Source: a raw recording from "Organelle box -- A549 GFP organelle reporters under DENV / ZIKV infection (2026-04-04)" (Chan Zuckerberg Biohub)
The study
Live A549 human lung adenocarcinoma cells, each well carrying one GFP-tagged organelle marker, were imaged in 3D every 6 hours on a spinning-disk confocal under three conditions: uninfected, dengue-infected and Zika-infected. For this marker each condition is one well with nine filmed fields.

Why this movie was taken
It is one field of the dengue well (C5) in a collection made to follow organelles under infection; it was not chosen for what it shows. Left: GFP-tagged RPL36, a marker for ribosomes, as a maximum projection that may not span the whole cell depth, reduced in size, with gamma 0.7 and fixed contrast; the brightest parts can saturate. Right: label-free phase reconstructed from brightfield, one plane. Scale 0.352 µm per pixel. There are only 5 frames, at 0, 6, 12, 18 and 24 h after the first; filming began a few hours after virus was added, and the dose is not given. No channel reports which cells are infected. Cells can move, divide or detach unseen between frames. Bleaching, drift and focus are uncorrected. Fields of one well may overlap and are not independent replicates.

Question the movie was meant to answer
In a well given dengue virus, do the RPL36 signal and the cells' number, shape and arrangement change over 24 h, and if so how? Any link to infection needs comparison with the uninfected well.

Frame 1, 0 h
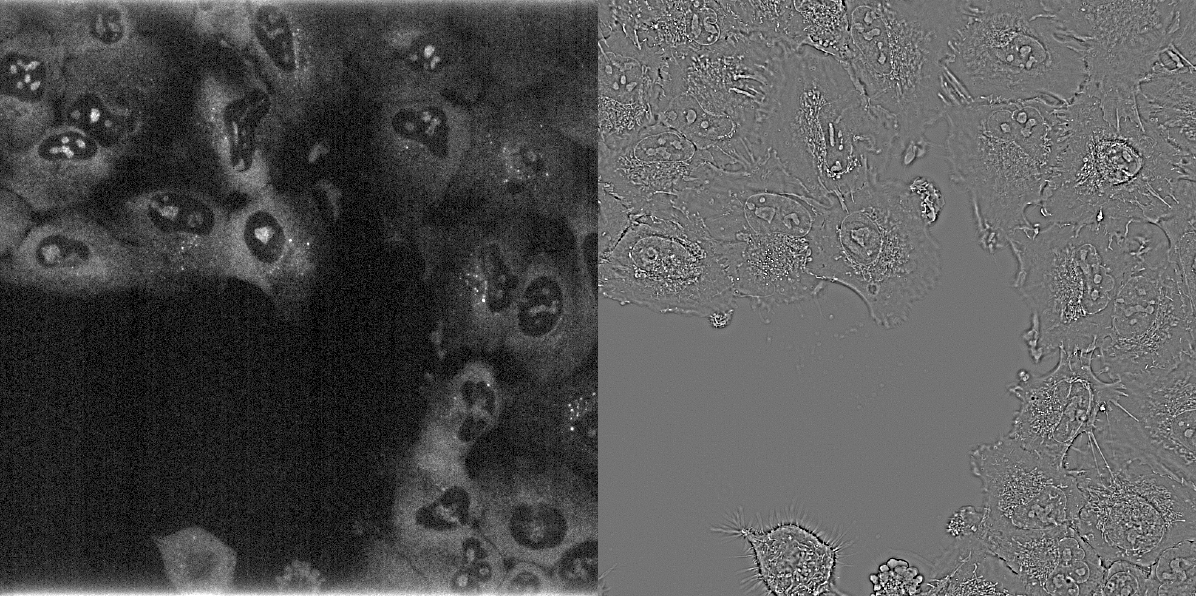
These A549 cells are making ribosomes and using them, and the RPL36-GFP tag marks both stages. RPL36 is a large-subunit protein: it is made in the cytoplasm, imported into the nucleus, built into pre-60S particles in the nucleolus, then exported to translate mRNA. The cells fit that route, with bright, irregular nucleoli in dark nucleoplasm, surrounded by a diffuse cytoplasmic haze of presumably mature ribosomes, though free tagged protein would look similar. Signal strength differs between neighbours, probably reflecting tag expression and cell thickness. The perinuclear puncta in some cells could be lysosomes, tagged aggregates or autofluorescence.

Dengue's plus-strand RNA genome has no ribosomes of its own; from other work, it is translated by host ribosomes at the ER [PMC6756788], where the virus also remodels membranes early in infection [PMC3366941]. The experiment asks whether ribosome distribution or cell survival then shifts.

Most cells are flat, well spread and joined in a sheet bordering a large cell-free gap, about 30% of the field, with thin lamellae reaching into it. One isolated cell is probably dividing: it is compact, held out by fine retraction fibres, and has no nucleoli, its RPL36 spread evenly except for a darker centre where condensed chromosomes would exclude it. In other mammalian cells the nucleolus disassembles at mitosis [PMC3347620] and rounding leaves such fibres [PMC9106588]; without a DNA label this stays an inference. A blebbed body nearby may be dying. A few hours after virus addition, nothing here identifies which cells are infected, so this is the field's starting point, not an uninfected baseline.

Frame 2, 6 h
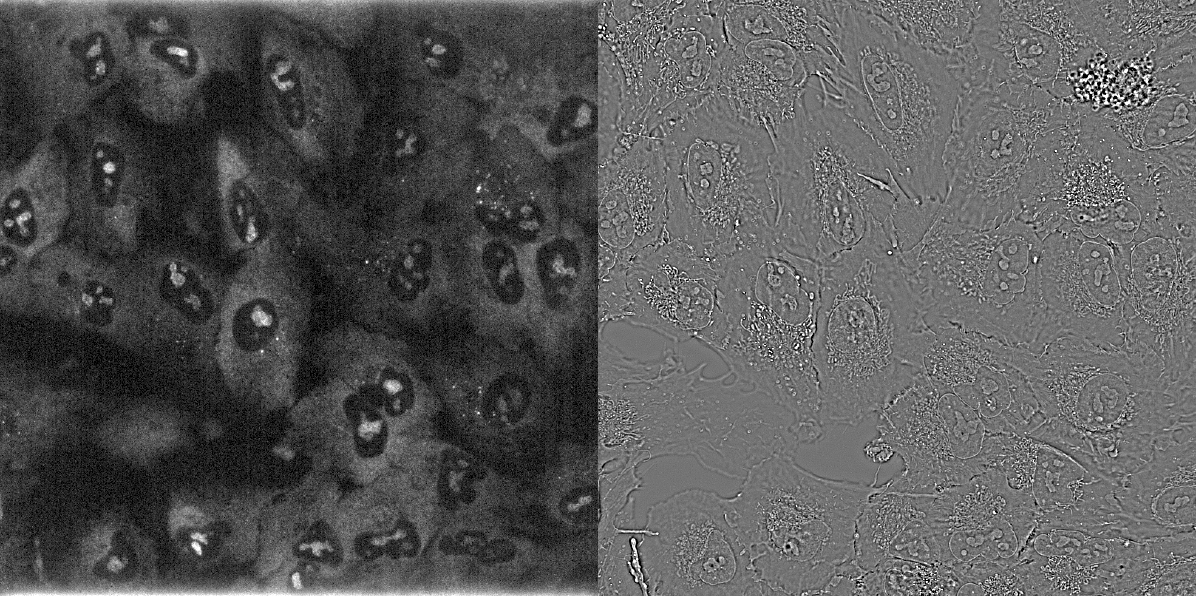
The sheet is closing the gap, mainly by cells crawling and spreading into free space: the cell-free area falls from about 30% of the field to a few per cent. The cell with one large nucleolus and the elongated one behind it both moved about 30 µm toward the gap, while a nucleus deep on the far side shifted only a few micrometres, so field drift alone cannot explain it. Cells beside the gap extend broad, thin lamellae, leaving only small openings. Actin-driven protrusion at the free edge probably powers this.

Division probably adds cells too. Where the compact, nucleolus-free cell stood, two spread cells now lie side by side, each with compact, bright nucleoli. They fit daughters that have re-spread and rebuilt nucleoli, although the division fell between frames and one or both could have crawled in.

The nucleoli stay bright and irregular and the nucleoplasm dark, with no obvious sign of nucleolar breakdown. One cell at the gap has several nuclei or a deeply lobed one. A coarse granular body near the opposite side may be a dying cell or debris. Vigorous gap closure argues against widespread early cell damage, but does not show whether these cells are infected.

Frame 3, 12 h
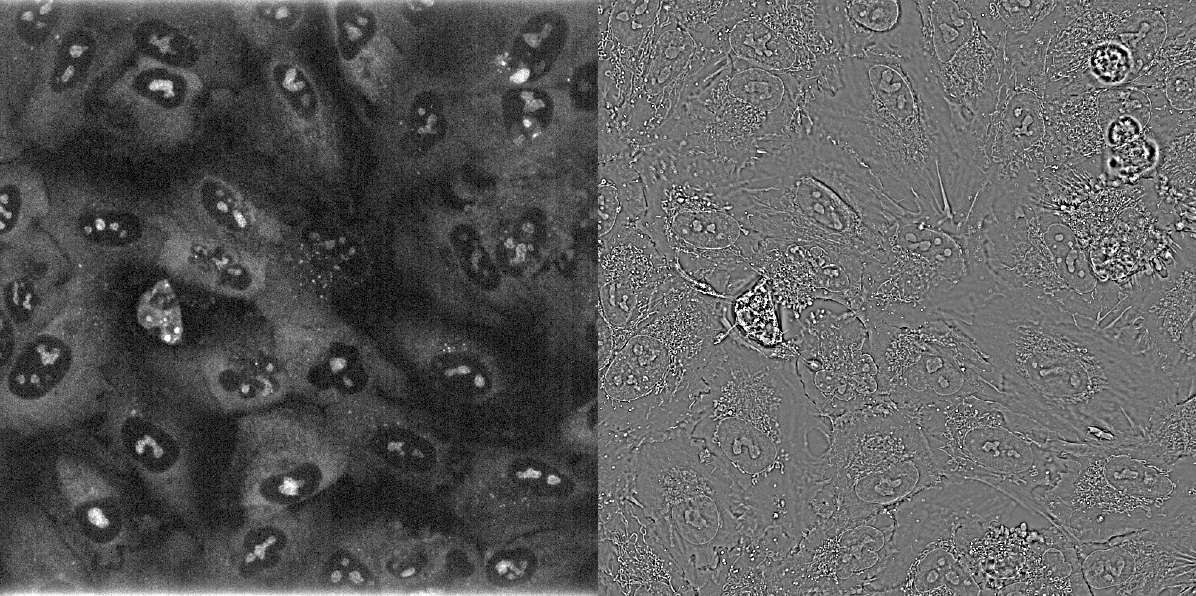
The sheet has all but finished closing the gap: spread cells with intact nuclei now fill the former opening, leaving only slit-like spaces, some beside a shrunken cell. Continued crawling and flattening probably did this, although unseen divisions could contribute. The cells have rearranged enough over six hours that many cannot be followed individually.

Alongside this, a few cells look damaged. One has shrunk into an angular, vacuolated body with thin retraction fibres, and its RPL36 signal is bright throughout with intense clumps, no longer divided into nucleolus, dark nucleoplasm and cytoplasm. Mitosis also removes nucleoli and leaves fibres, but the compact cell at 0 h had smooth, even RPL36; clumping with vacuolation instead suggests a dying cell, possibly apoptotic. Two refractile, blebbed bodies on the far side lie with RPL36 clumps and could be dead cells or debris lying on the sheet. Two other areas are coarsely granular in the label-free view, yet the nuclei there keep their nucleoli.

Two nearby cells have patchy nuclei, possibly lobed, fragmented or indented by vacuoles, and another's is three-lobed; A549 nuclei can be irregular without virus. Most cells keep compact nucleoli and dark nucleoplasm, so ribosome assembly shows no general collapse. Isolated death cannot be assigned to dengue without the uninfected well.

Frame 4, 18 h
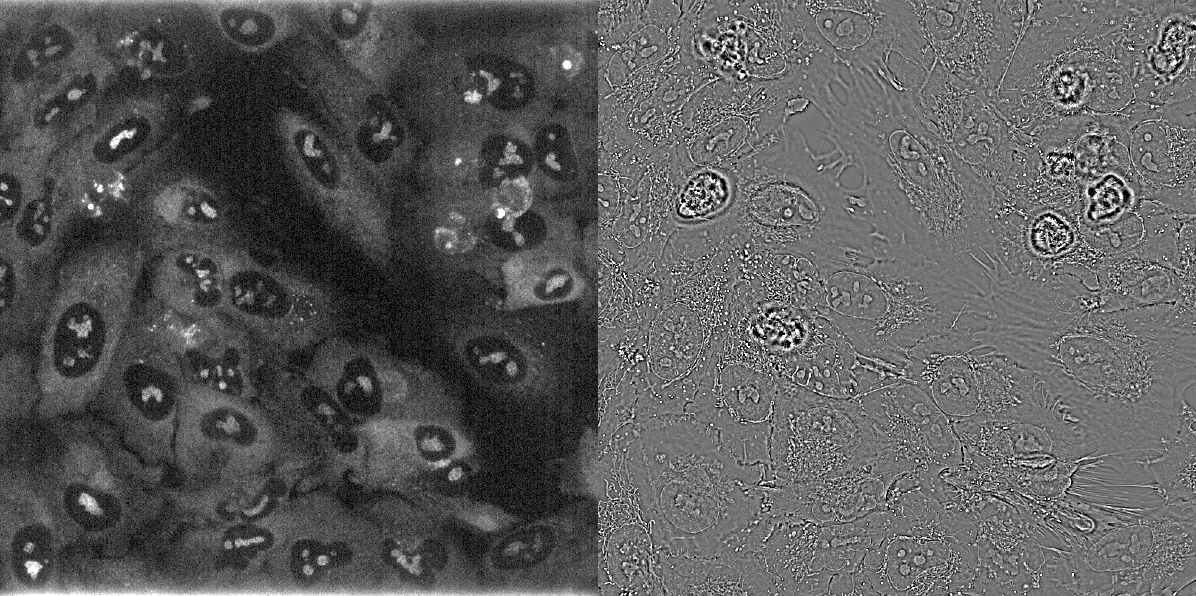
Cell debris is accumulating while most of the sheet stays alive. Refractile, rounded bodies rise from a few to about eight, and several carry RPL36 clumps or a diffuse shell with bright spots, consistent with tagged protein condensed in dying cells or their fragments. The angular cell is gone; a refractile body with scattered RPL36 clumps close by may be its remains. Some bodies overlie cells with intact nuclei, so they may lie on neighbours or have been engulfed by them.

The two cells with patchy nuclei probably persist, still showing distinct nucleoli within lobed nuclei, which favours stable lobing over apoptotic fragmentation. Most other cells also keep nucleoli and cytoplasmic signal, so ribosome assembly has not visibly collapsed.

A broad, RPL36-poor band now crosses the sheet where at 12 h it was narrower and patchier. Fine ripples and straight fibres run through most of it, so cells have probably stretched into thin lamellae there, too thin to hold much ribosomal signal. A few smooth patches, each only about 10 µm across, look cell-free, suggesting that the closed sheet has begun to part locally. Cells pulling on attachments to neighbours, or loss of a cell, could do this. Dengue, crowding and ordinary turnover remain possible causes of death.

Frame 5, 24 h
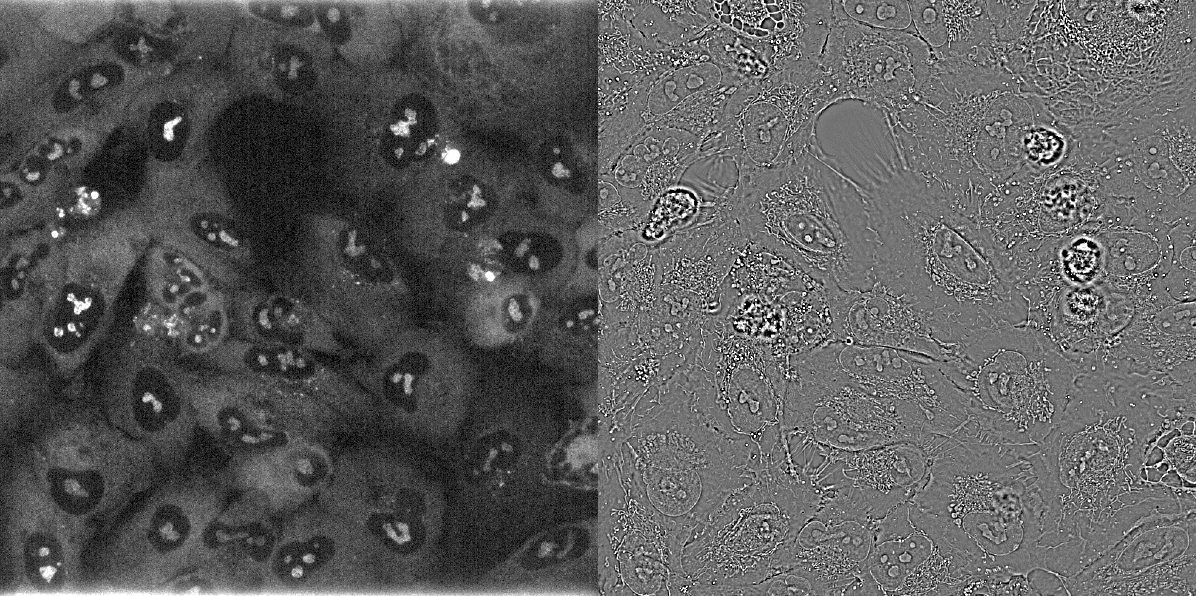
The living cells have spread back across much of the RPL36-poor band, bringing nuclei and cytoplasmic signal into it, yet the sheet has also torn open further at one point. A smooth, cell-free hole about 20 to 30 µm across, with an arched margin and a rippled, thin lamella beside it, has grown from patches only about 10 µm across at 18 h. A smaller arched space spanned by a rippled film has opened beside a refractile body. Such arched margins suggest edges under tension, perhaps carried by actin cables.

Debris has stopped accumulating visibly: about seven refractile bodies remain, several still carrying condensed RPL36 clumps. One overlies the lobed-nucleus cluster, where one cell's nucleus now looks split into several dark compartments, most with nucleoli. This could be deepening lobing, multinucleation or early fragmentation.

Newly visible at the field's edges are heavily vacuolated or reticulated cells, one with RPL36 confined between large vacuoles. A related flavivirus, Zika, causes such vacuolation in other cells [PMC7508361], but stress, engulfment or cells entering the view are alternatives.

Most cells keep bright nucleoli in dark nucleoplasm, so over 24 h ribosome distribution stays broadly normal. Refractile bodies stay scarce in three fields of the uninfected well, so death is more evident here, but one well of each kind cannot prove dengue the cause.

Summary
These A549 cells make ribosomes throughout the movie. RPL36-GFP marks large-subunit assembly in nucleoli and a cytoplasmic pool, presumably mature ribosomes plus some free protein. Dengue, from other work, uses host ribosomes at the ER to translate its genome [PMC6756788].

At 0 h the sheet borders a cell-free gap of about 30% of the field, and one compact cell without nucleoli is probably in mitosis. By 6 h cells have crawled about 30 µm into the gap behind broad lamellae, and two spread cells, probably daughters, lie where the compact cell stood. By 12 h cells occupy nearly all of it. Visible nuclei rise from roughly 20 to the mid-30s, through immigration and probably division.

Damage appears alongside this growth. At 12 h one cell is shrunken and vacuolated with clumped RPL36, probably dying. By 18 h about eight refractile bodies are present, several with RPL36 clumps, and an RPL36-poor band, mostly thin lamella, crosses the sheet. By 24 h cells have refilled much of the band, but small breaks have grown into a smooth hole about 20 to 30 µm across; debris is no longer increasing, and heavily vacuolated cells appear at the field's edges. Most cells keep bright nucleoli in dark nucleoplasm.

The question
The movie partly answers it. Cell number and arrangement clearly change: a gapped sheet becomes nearly continuous (0 to 12 h), thins locally (18 h), then partly refills while one hole enlarges (24 h). A minority of cells die or change shape: the shrunken cell at 12 h, debris at 18 h, vacuolated cells at 24 h. RPL36 distribution stays broadly normal in most cells, with nucleoli about twice as bright as the surrounding cytoplasm at every time, as in uninfected cells; clumping is mainly in debris and damaged cells. Subtle intensity changes cannot be judged, because expression, thickness and focus vary.

In three fields of the uninfected well, cells also fill gaps, more slowly from a sparser start, and compact mitotic-looking cells and lobed nuclei occur there too, so these need no virus. Refractile bodies differ: they are rare in those uninfected fields at 18 and 24 h, even when nearly confluent, but accumulate here and in two other dengue fields. Excess death in the dengue well is therefore likely, and dengue is a plausible cause. It is not proven: infected cells are unmarked, the dose is unknown, starting density differs and each condition is one well.

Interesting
1. Neighbours may be engulfing dead cells. At 18 and 24 h, refractile bodies with RPL36 clumps overlie cells with intact nuclei, and airway epithelial cells can ingest apoptotic cells in other work [PMC7448217]. Confidence is low to moderate, since debris may only rest on top. 3D membrane imaging with an acidification reporter, plus viral antigen staining, would test engulfment and whether the corpses were infected.

2. One cluster has lobed nuclei at 12 and 18 h, and at 24 h a nucleus divided into several compartments, most with nucleoli. This could be failed division, indentation by vacuoles or early fragmentation. I am confident of the shape, less so that it is the same cell; lobed nuclei in uninfected fields weaken a viral reading. Lamin and DNA labels with filming every few minutes would separate these.

3. Vacuolated cells at 24 h, one with RPL36 confined between vacuoles, could reflect virus-induced or stress vacuolation, or engulfment. A similar cell appears in another dengue field at 24 h, and I saw none in the uninfected fields, but numbers are tiny. Confidence in a viral cause is low. ER and lysosome markers with dengue NS3 or double-stranded RNA staining, compared with uninfected cells, would test it.

